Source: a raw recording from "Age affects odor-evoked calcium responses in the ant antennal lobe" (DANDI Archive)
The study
The authors image calcium in the antennal lobe of living clonal raider ants (Ooceraea biroi) given general odorants or alarm pheromones at 3% or 48%, and ask whether odour coding differs between ants about two weeks and about two months old.

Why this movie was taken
It is one of many recordings in that comparison, not chosen for what it shows. A 20-day-old worker receives 48% ethylpyrazine (general odorant), triggered from 2.4 to 7.4 s. GCaMP6s (brighter when calcium rises) is in Orco-positive olfactory sensory neurons, whose axons end in the glomeruli. Right lobe; up is lateral, right is anterior. Top row: mean of 4 planes 25-70 µm deep; bottom: mean of 4 planes 85-130 µm deep; glomeruli outside these planes are missed. Left: fluorescence. Right: dF/F against the first 3 volumes (black -25%, dark grey no change, light grey +75%, white +250%). Two-photon, 40 volumes 1.21 s apart, 0 to 47.18 s; 0.385 µm per pixel. Volumes are aligned in x and y only, so depth shifts can cause flicker or lobe-wide mottling; bleaching is uncorrected. Contrast differs between rows.

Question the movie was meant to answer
Does calcium in the sensory axons change around the ethylpyrazine stimulus, and if so where, when and in which direction?

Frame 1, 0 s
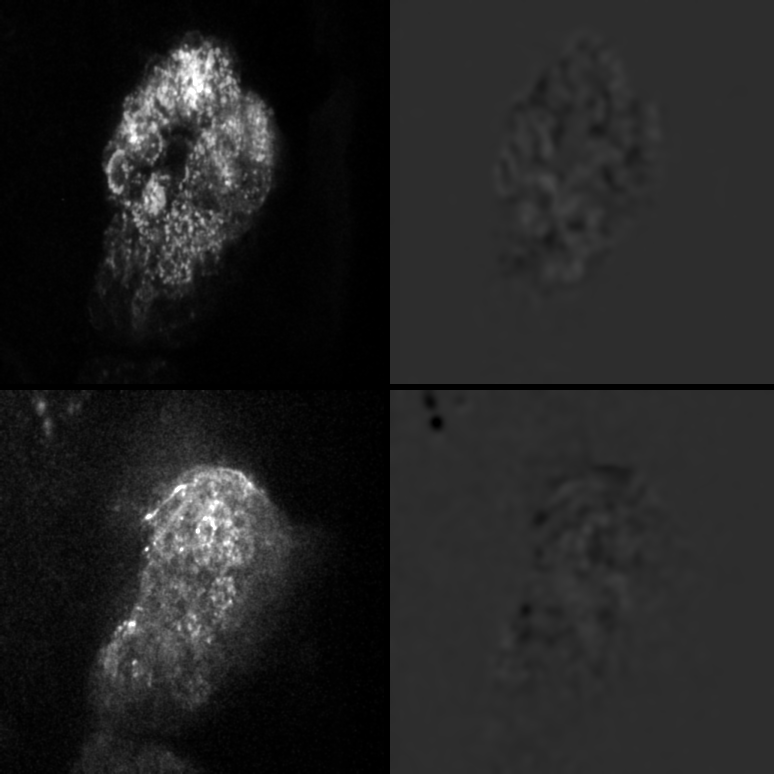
The antennal lobe is at rest, about 2.4 s before the odour trigger. Olfactory sensory neurons in the antenna each generally express one odorant receptor with the co-receptor Orco, and axons sharing a receptor are thought to converge on one glomerulus, where they drive projection and local neurons. When an odorant opens the receptor channels, spikes reach the axon terminals and calcium enters, so GCaMP6s here reports sensory input, not the lobe's output. Clonal raider ants have about 500 glomeruli, so a general odorant such as ethylpyrazine might engage only a few of them.

Resting GCaMP6s already outlines the input layer: granular terminals fill the shallow lobe, and some posterior glomeruli appear as bright rims around dimmer centres, probably because sensory axons end in the glomerular shell. The dark core probably holds unlabelled neurites of other neurons. In the deeper planes, bright strands along the lateral and posterior surface are probably axon bundles. Resting brightness reflects axon density and indicator level as well as calcium.

No glomerulus stands out in dF/F; the weak mottling fits noise or slight movement. This frame is part of its own baseline, so flatness is expected and does not prove the axons are silent.

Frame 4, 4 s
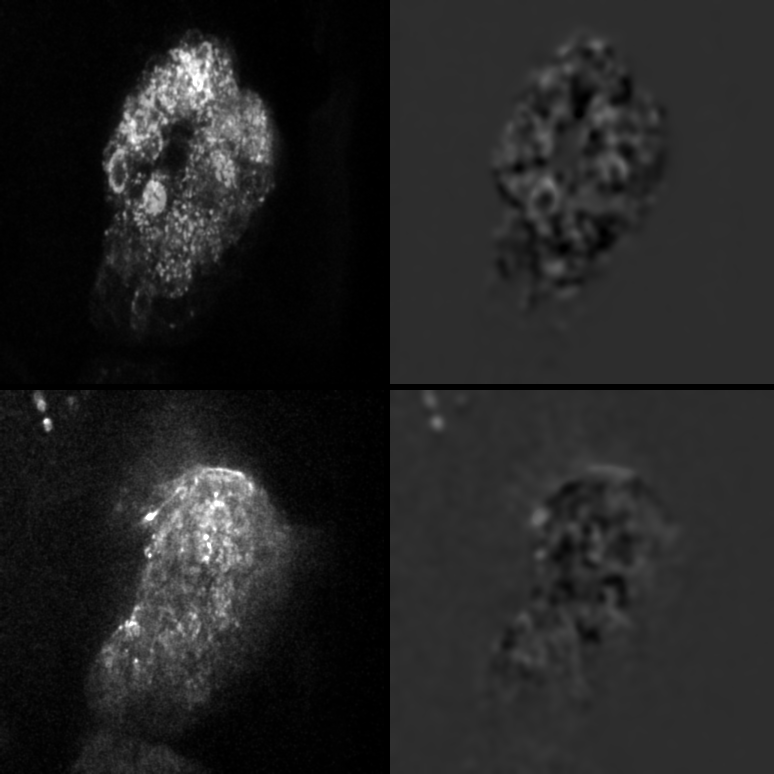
The lobe appears to have shifted in depth about 1.2 s after the odour trigger, and no sensory input to a particular glomerulus can be separated from that movement. A smaller shift mottled the shallow lobe at 1 s, before any odour, so movement does not need ethylpyrazine. By 4 s both depth ranges change together: in the shallow planes a posterior ring narrows, its rounded neighbour widens around a small dark cleft, and outlines of other glomeruli appear anteriorly and medially, while the rings in the deep planes lose definition. Calcium entry should brighten terminals in place, not redraw glomerular borders.

In dF/F, gains and losses lie side by side across the lobe. The clearest, a bright rim around a dark core at that rounded glomerulus, fits another cross-section through the same structure, though a small calcium rise in its axons could be hidden there. A contraction of muscles or the gut, or haemolymph pumping, probably moved the brain.

Small spots outside the lobe, beyond its posterior-lateral edge, were already brightening as the trigger opened, so they are not evidence of an odour response.

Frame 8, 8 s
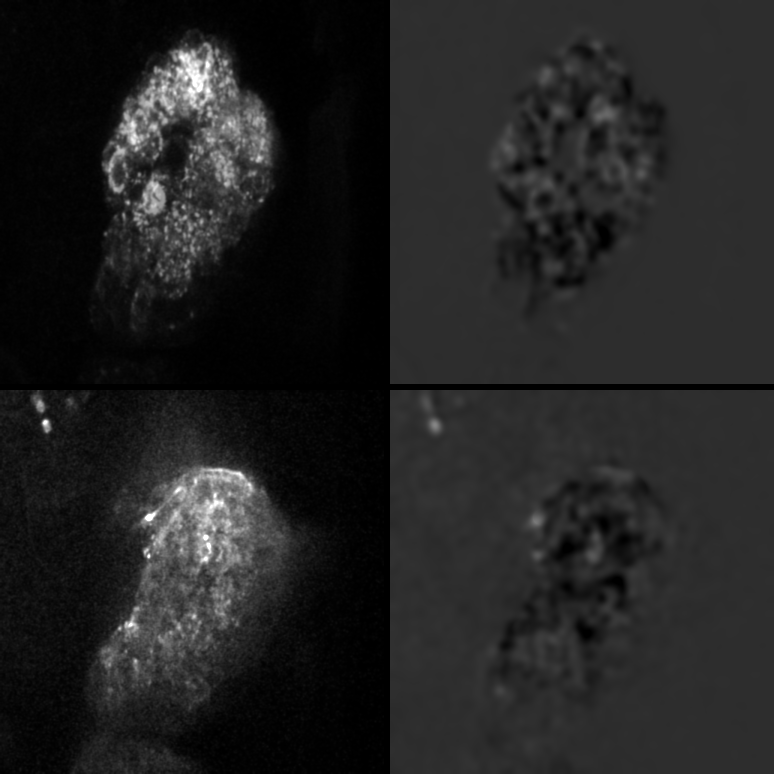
Terminals in one dim, rounded area near the anterior edge of the lobe begin to brighten at about 7 s, late in the odour pulse, and are stronger at 8 s, which is the first sign of possible sensory input. They rise from about 7% below baseline at 4 s to 14% above it at 8 s. The rim around the rounded posterior glomerulus, which tracks the lobe's quick movement, is about as bright at 7 s as at 4 s, so a return to the same depth does not explain the rise; slow drift still could. A delay of about 5 s from the trigger would be plausible if ethylpyrazine takes time to reach and build up at the antenna.

Elsewhere movement dominates. Gains fade at about 6 s and return by 7 s, while the losses hold. A patch anterolateral to the unlabelled core is bright at 7 to 8 s, but it was already raised at 2 s, as the trigger opened, and more so at 4 s, so it fits movement better than odour. In the deep planes losses now dominate; a depth shift, perhaps with bleaching, explains this more simply than reduced sensory firing.

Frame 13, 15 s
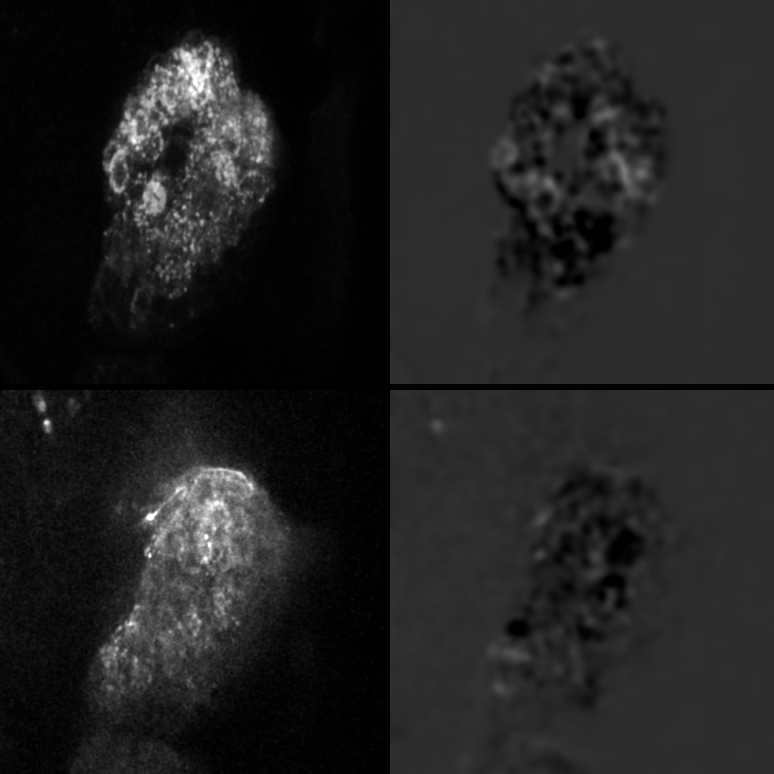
The anterior terminals now look like the best evidence of odour input: their rounded area reaches about 24% above baseline by 11 s and holds there to 15 s. It stays raised both at 11 s, when the rim around the rounded posterior glomerulus fades and most other gains weaken, and at 12 to 15 s, when that rim returns. Because it began to rise before the trigger ended, its continued growth fits slow calcium build-up or lingering odorant. In another recording of this ant with ethylpyrazine the same place brightens from late in the pulse, whereas with the alarm pheromone 4-methyl-3-heptanol it dims. That favours receptor-driven input, though the second ethylpyrazine recording also moved strongly as it rose.

Beside this area a thin streak follows its border with a brighter glomerulus, so part of the gain is probably a border sliding into the planes.

Slow drift adds to the quick movement. By 15 s the medial losses are deeper than at 8 s, and in the deep planes a bright posterior strand has dimmed by about a quarter to a compact loss, as if an axon bundle left the imaged depth; bleaching may add to this.

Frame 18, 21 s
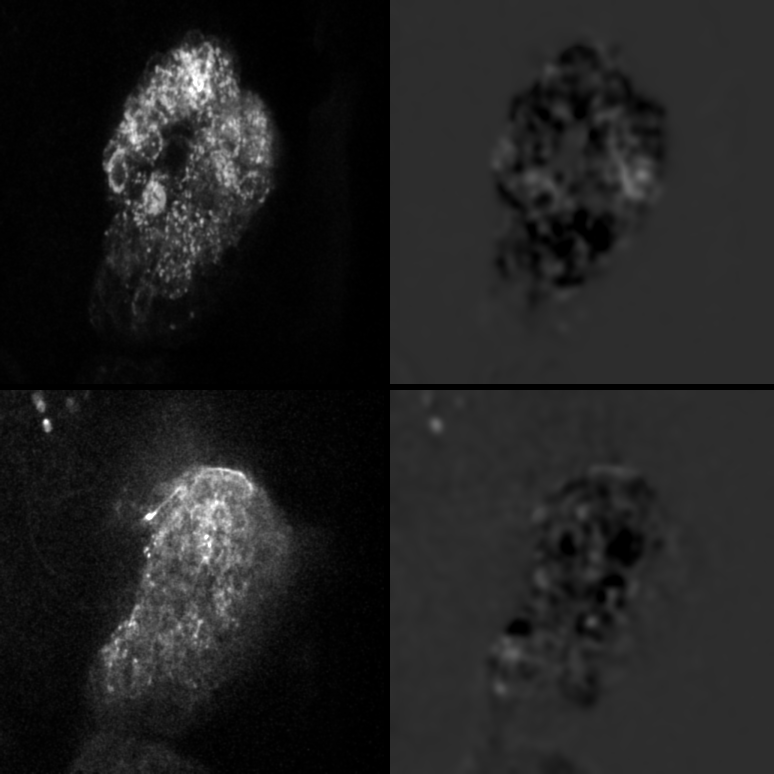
The anterior terminals hold their raised signal, about 25 to 27% above baseline about 13 s after the trigger ended, while the anterior terminals lateral to them have dimmed. The signal is similar whether the rim around the rounded posterior glomerulus is weak, at 16 s, or bright, at 17 and 19 s, so the lobe's quick movement does not produce it. Calcium held this long needs continued entry or slow clearance; lingering odorant is the likeliest reason. In another ant, Camponotus, odour signals in antennal-lobe projection neurons often return to baseline only over several seconds, and some stay raised longer [PMC2841603], so persistence alone does not argue against a response. Slow drift remains the main alternative, especially for the adjoining streak.

Losses spread along the lateral lobe and, in the deep planes, darken at a second compact spot near the older ones. Uniform bleaching alone would not be so patchy. Just medial to the compact posterior loss, two small deep patches have brightened by up to about 20%. They lie beside a loss and did not brighten in the other ethylpyrazine recording of this ant, so displaced anatomy is more likely there than odour input.

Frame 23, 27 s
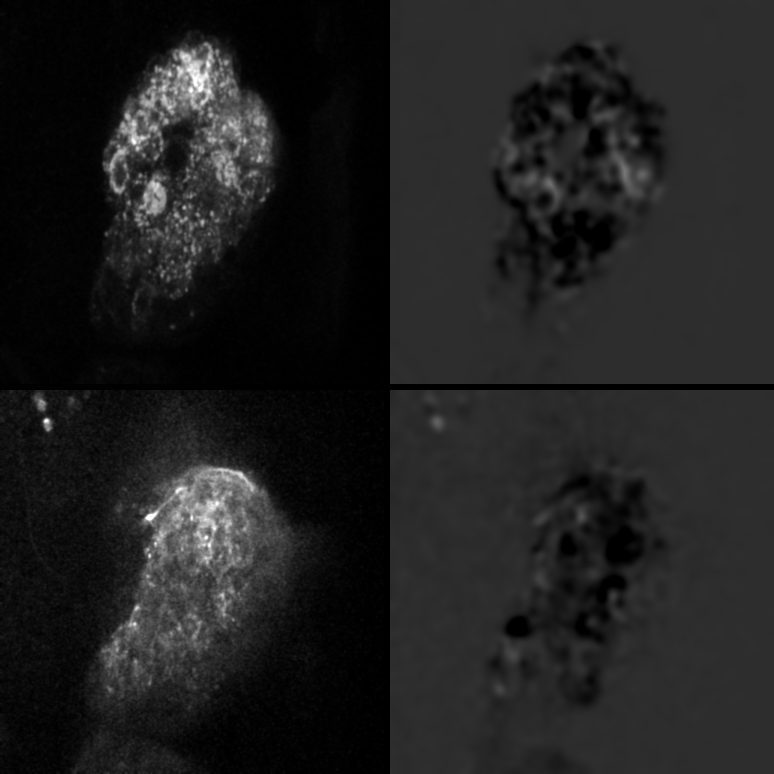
The anterior terminals reach their highest signal, about 30% above baseline at 22 s, and slip to about 20% by 27 s, so their calcium may be starting to decline some 15 to 20 s after the trigger ended. Part of this fall may be movement: the rim around the rounded posterior glomerulus is weak until 24 s and returns by 25 to 27 s, and the anterior signal tends to dip when that rim is bright. Yet at 19 s the rim was equally bright and the anterior signal stronger, which leaves room for a slow decay. No other shallow glomerulus shows a comparable rise.

In the deep planes, the lateral surface strand stays slightly raised to 25 s and dims by 27 s, probably because this axon bundle tilted or slid out of depth. The compact deep losses hold nearly the same places and outlines. Odorants can inhibit sensory neurons in other insects, and GABA from local neurons can lower calcium in their terminals, but such suppression would usually ease once odour clears. Lasting losses beside small gains better fit bright structures displaced by slow drift, with bleaching perhaps adding to them.

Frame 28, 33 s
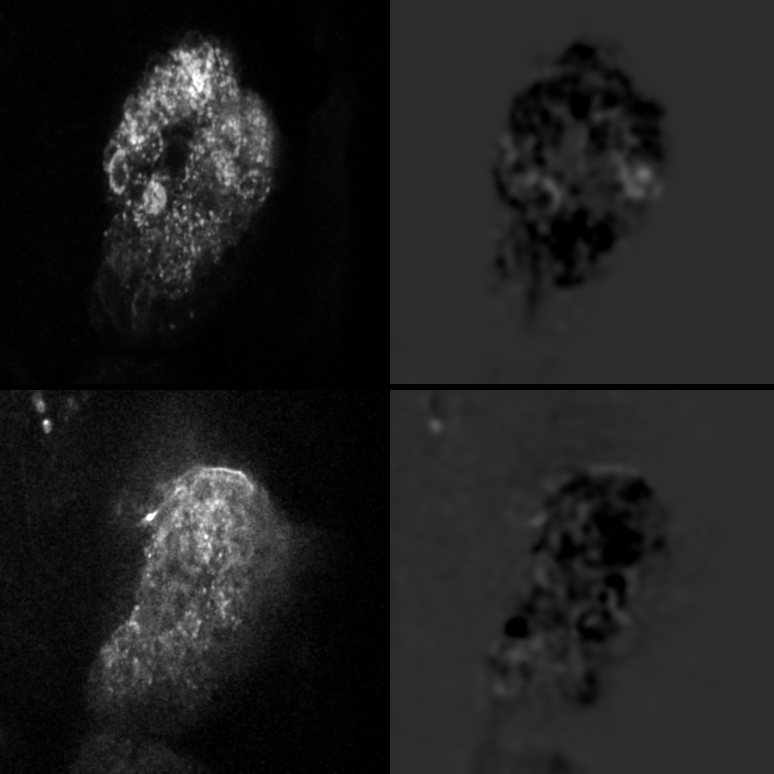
The anterior terminals remain raised by about 22 to 26%, about 25 s after the trigger ended, while the lobe goes through another movement cycle. The rim around the rounded posterior glomerulus nearly vanishes at 29 to 30 s and returns by 31 to 33 s. The anterior signal follows this cycle in mirror image: its round centre strengthens and its streak blurs at 29 to 30 s, then the streak sharpens again. Movement therefore shapes the patch and adds or removes a few percent, but the standing rise is several times larger than that modulation. A slow, still uncleared calcium signal seen through a moving border explains both features; slow drift alone is possible but less likely.

In the deep planes, the two small posterior-medial patches have faded to about 5%. The lateral surface strand is slightly raised again at 31 s while the losses just beneath it spread and merge by 33 s. Gain beside loss suggests further tilt or depth drift, perhaps with bleaching, rather than delayed inhibition of the axons.

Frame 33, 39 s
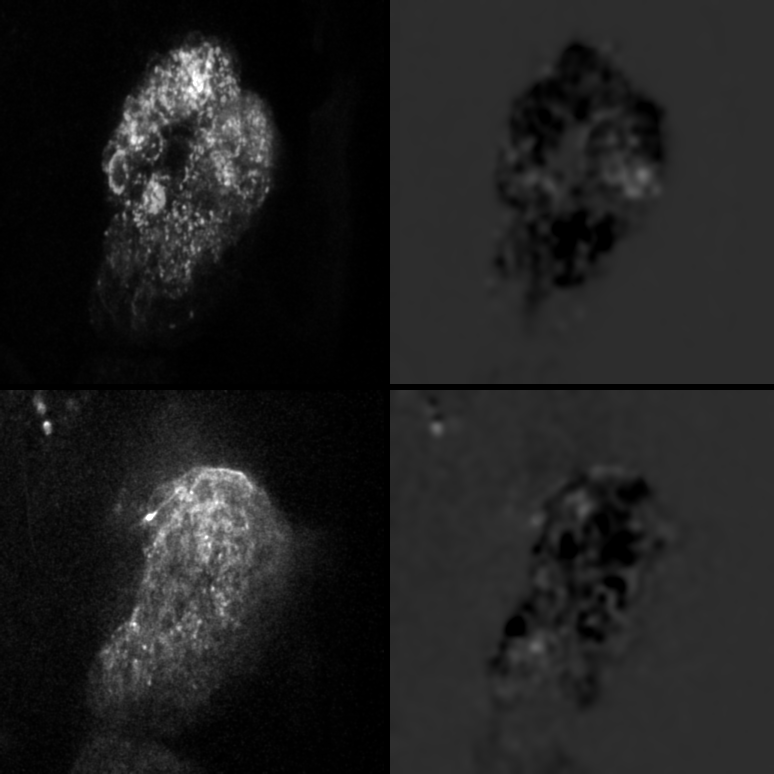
The anterior terminals keep about 20 to 25% extra signal about 31 s after the trigger ended, and no new glomerulus joins them. The lobe still moves: the rim around the rounded posterior glomerulus fades at 34 to 35 s, returns at 36 s and is weak again by 39 s. Its clear fadings are spaced irregularly, about 4 to 7 s apart, so I would call this recurrent movement rather than a rhythm. Haemolymph pumping or gut contraction could cause it, and since one volume takes 1.21 s, a faster pulse could be undersampled into it.

The anterior patch repeats its mirror-image change, its centre spreading as the posterior rim fades and its streak sharpening at 36 s as the rim returns. Movement accounts for that change in shape, but not for a centre that stays bright in both states.

In the deep planes, the axon strand along the posterior-lateral edge, with a bright swelling at its outer end, remains traceable as it was before; a bright cluster appears where it meets the lobe by 39 s. Structures entering the imaged depth explain this better than axons recovering from inhibition.

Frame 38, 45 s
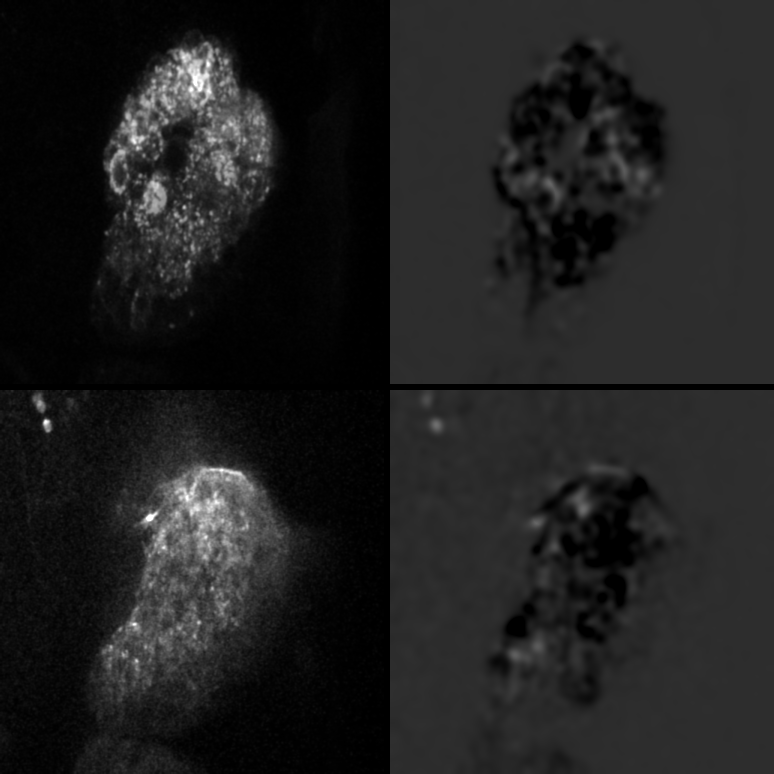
The anterior terminals lose signal over this interval, from about 23% above baseline at 40 s to 15% at 45 s, as expected if their calcium is slowly clearing. The rim around the rounded posterior glomerulus returns from 40 s, is sharpest at 42 s and persists at 45 s only slightly weaker, and the anterior signal tends to dip when that rim is bright. Movement may therefore exaggerate the fall, but the anterior signal is now below its level in earlier bright-rim states, about 27% at 19 s and 20% at 27 and 36 s. Slow clearance, bleaching or drift could each contribute.

A thin band of loss opens along the lobe edge beside the posterior rim; such paired gain and loss suggests a displaced border. The posterior rim shows no fading at about 44 s, further evidence that the movement is irregular.

In the deep planes, the posterior-lateral axon strand thins but its bright swelling stays, and nearby losses merge, fitting slight movement out of depth, perhaps with bleaching.

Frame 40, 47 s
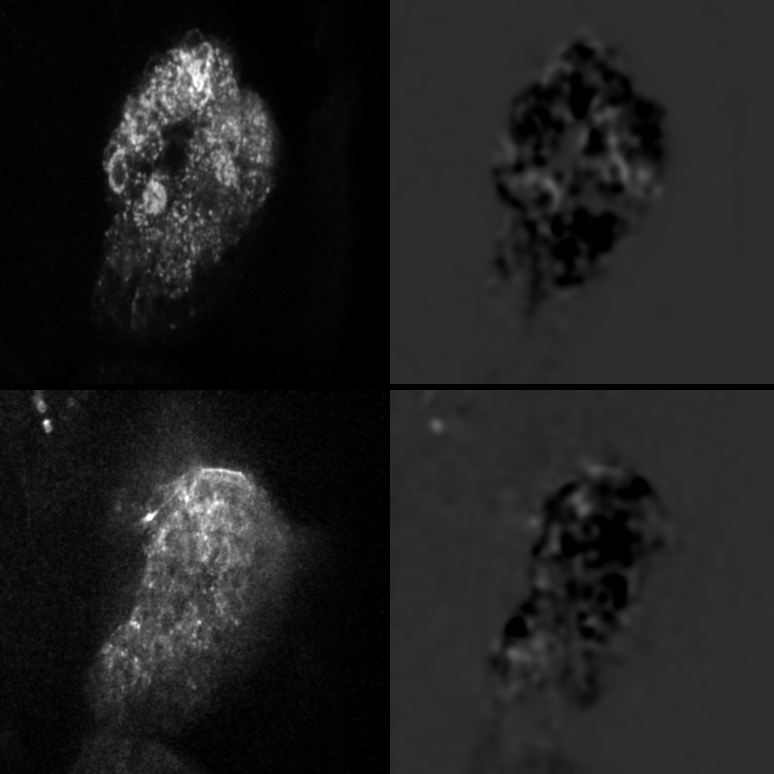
The anterior terminals end the recording at about 13% above baseline, less than half their peak, about 40 s after the trigger ended. A rise that began late in the odour pulse, peaked well after it and has partly declined fits a slow sensory response to ethylpyrazine, although movement, drift and bleaching all shape its tail.

Over these last volumes the posterior glomerulus keeps its rim, with a deeper band of loss beside it at 46 s that eases by 47 s. In the deep planes, the posterior-lateral axon strand is a little clearer again, and one spot outside the lobe nearly vanishes. These small changes fit residual depth movement.

The main losses stay in place, and the shallow lobe as a whole ends about 17% dimmer. Because the baseline comes from only the first three volumes, a lobe that settles at another depth would keep such a pattern even if axon firing never changed; bleaching probably adds to the losses.

The movie therefore shows one probable local rise in sensory input and no convincing suppression. Weaker responses hidden by movement, or in glomeruli outside these planes, remain possible.

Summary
In the clonal raider ant, antennal sensory neurons sharing an odorant receptor are thought to send their axons to one glomerulus, where calcium entry at the terminals drives transmitter release onto lobe neurons. GCaMP6s therefore reports the lobe's input. At 0 s, resting signal outlines granular terminals, some rim-like glomeruli, an unlabelled core and surface axon strands. The lobe shifts in depth from the start, clearly by 4 s, with gains beside losses in both depth ranges. The rounded posterior glomerulus gains and loses a bright rim repeatedly, clear at 8, 27 and 47 s and nearly gone at 39 s. A dim, rounded anterior patch behaves differently. It is slightly below baseline at 4 s, starts to brighten at about 7 s, late in the pulse, reaches about 24% at 11 s and 30% at 22 s, stays above 20% at most times to 40 s and ends at 13%. Movement modulates it by a few percent and sharpens a streak on its border. Medial and deep losses develop after the trigger starts and largely hold to 47 s; slow drift, probably with bleaching, explains these better than reduced firing.

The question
Probably yes, in one place: calcium rises in sensory axons near the lobe's anterior edge from about 7 s, 5 s after the trigger started, and outlasts the pulse by tens of seconds. Compared at similar movement states, these terminals still climb from below baseline at 4 s to about 27% at 19 s, then decline. The same place brightens in a second ethylpyrazine recording of this ant and dims when the ant receives the alarm pheromone 4-methyl-3-heptanol; two other ants given ethylpyrazine brighten in a similar anterior position from about 5 to 7 s. The second recording moved strongly as its patch rose, and matching glomeruli between ants is only by position, so I am fairly confident rather than certain. The medial and deep losses are not convincing inhibition: they persist, sit beside gains, and losses in the same deep places also develop with the alarm pheromone. Other weak input hidden by motion, or outside these planes, cannot be excluded, and I have seen no solvent control.

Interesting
1. The anterior signal is slow: it peaks about 15 s after the trigger ends and is still raised at 47 s. Lingering odorant, prolonged firing or slow calcium clearance could hold it up, with drift adding to the tail. I am fairly sure it persists, but not why. Measuring odour concentration at the antenna while recording antennal spikes would separate these.

2. The lobe moves repeatedly, at irregular intervals of about 4 to 7 s. Haemolymph pumping or gut or muscle contraction could drive it. I am fairly sure of movement but not of the source or any true period, given 1.21 s sampling. Fast single-plane imaging alongside a video of the body and a calcium-insensitive fluorophore would help.

3. A deep posterior-lateral strand ends in a bright swelling beyond the lobe edge, visible throughout. It could be sensory axons running to another target, a bundle leaving the imaged depth, or, less expectedly, a labelled cell body with its process. I am unsure; tracing sparsely labelled cells would distinguish these.

